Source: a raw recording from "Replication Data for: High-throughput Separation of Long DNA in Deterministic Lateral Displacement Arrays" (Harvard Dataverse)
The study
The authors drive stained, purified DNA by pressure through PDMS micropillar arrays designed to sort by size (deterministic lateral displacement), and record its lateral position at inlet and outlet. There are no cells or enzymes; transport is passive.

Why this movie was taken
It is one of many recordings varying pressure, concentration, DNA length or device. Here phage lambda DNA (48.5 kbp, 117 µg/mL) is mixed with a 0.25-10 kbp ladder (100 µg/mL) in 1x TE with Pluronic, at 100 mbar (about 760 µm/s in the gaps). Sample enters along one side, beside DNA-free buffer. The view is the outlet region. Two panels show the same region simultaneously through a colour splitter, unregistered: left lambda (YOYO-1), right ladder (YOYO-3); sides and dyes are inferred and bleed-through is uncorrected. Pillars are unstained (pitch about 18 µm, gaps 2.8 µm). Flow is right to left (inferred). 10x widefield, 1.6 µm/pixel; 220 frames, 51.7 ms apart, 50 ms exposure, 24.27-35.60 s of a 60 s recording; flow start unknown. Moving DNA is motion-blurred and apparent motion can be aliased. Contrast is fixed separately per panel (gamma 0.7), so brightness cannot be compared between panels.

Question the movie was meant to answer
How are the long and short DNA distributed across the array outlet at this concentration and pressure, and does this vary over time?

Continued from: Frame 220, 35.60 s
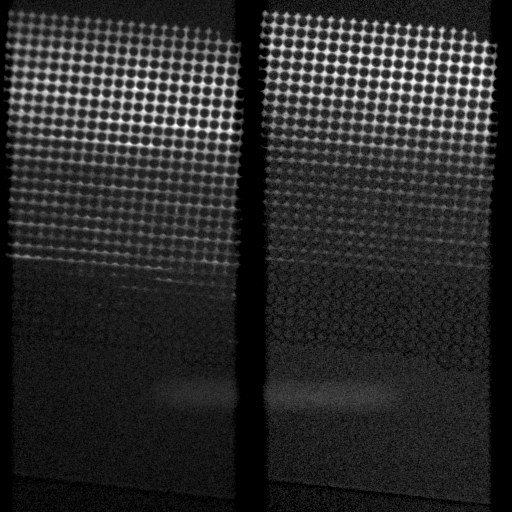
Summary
Pressure drives lambda and ladder DNA through the pillar array. Repeated pillar encounters probably bump long, deformable coils sideways, while short fragments mostly follow the streamlines. From 24.27 to 35.60 s, lambda stays sparse beside the sample-side wall, peaks several rows inward and extends in lanes toward the buffer; the ladder is concentrated from the wall through about a dozen rows.

The dense core widens and narrows by about half a row to one and a half rows over roughly a second, on top of a slower change. It is broadest from about 27 to 30.4 s, with a brief narrowing near 28.9 s. From 30.4 to 32 s both populations draw in by one to two rows and dim by about a sixth; the core is narrowest near 31.8-32.8 s and later recovers only partly, as near 34.05 s. Changes appear upstream first and then travel downstream, so the flow probably carries in concentration variations. They move at about 500 µm/s in the dense rows, 600-800 µm/s at the flank and 850-1000 µm/s in the fringe. Crowded DNA probably raises the local viscosity and slows its own flow.

Outer lanes receive lambda in pulses. Beyond them, a few compact lambda objects pass singly or in bursts at about 330-980 µm/s. Lambda occasionally hooks on a pillar, once for about 0.4 s (27.7-28.1 s). The recording ends with the boundary still fluctuating.

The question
The movie answers this partly. Lambda lies farther toward the buffer than the ladder throughout, by about one and a half rows at half height, but the populations overlap broadly, so sorting is incomplete. The distribution varies: both edges shift together over about two rows in all, narrowing after 30.4 s, with no lasting improvement in sorting. A companion recording at the same pressure with 3.7 µg/mL lambda looks different: lambda peaks near rows 11-12 rather than 7-9, the ladder ends nearer the wall, and the ladder's edge wanders by under a tenth of a row rather than half a row. That fits crowding spoiling both separation and steadiness. In other work 400 µg/mL lambda is about four times the overlap concentration and forms waves that disturb this kind of sorting (PMC10893274), so 117 µg/mL is close to overlap. One recording per condition cannot exclude a difference in feed, or show whether fluctuations begin at the inlet. Uncorrected bleed-through, inferred dyes, unregistered panels and separate contrast prevent quantifying purity, and the ladder's individual lengths are not resolved.

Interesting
First, the dense core travels at about half the speed of the fringe, in both panels. Higher viscosity among crowded coils is the likely reason, but drag on pillars or different depths could contribute. I am fairly confident of the gradient, less of its cause. Tracer beads imaged across rows at several lambda concentrations would test it.

Second, the ladder's edge shifts with lambda's, and ladder-panel fluctuations per unit of lambda are about 0.6 in the core, 0.3-0.45 in the fringe and only about 0.1-0.2 for isolated lambda objects. Bleed-through alone would give one constant ratio, so ladder carried with lambda, a shared supply change or transferred dye must add to it. Single-dye controls, ladder alone, and simultaneous inlet and outlet recordings would separate these.

Third, outer lanes carry lambda trains over 100 µm long (28.41 and about 32 s), longer than one stretched molecule plus blur and usually brighter than the compact objects. They contain several molecules, but whether these are entangled is unknown. Far-displaced objects also differ in speed within one row (31.82 s), and some quicken midway, from about 330 to 530 µm/s by 29.4 s and from about 350 to 700 µm/s by 33.32 s. Pillar contact, channel depth or conformation could explain this. Millisecond strobed imaging with sparsely labelled lambda would help with both.

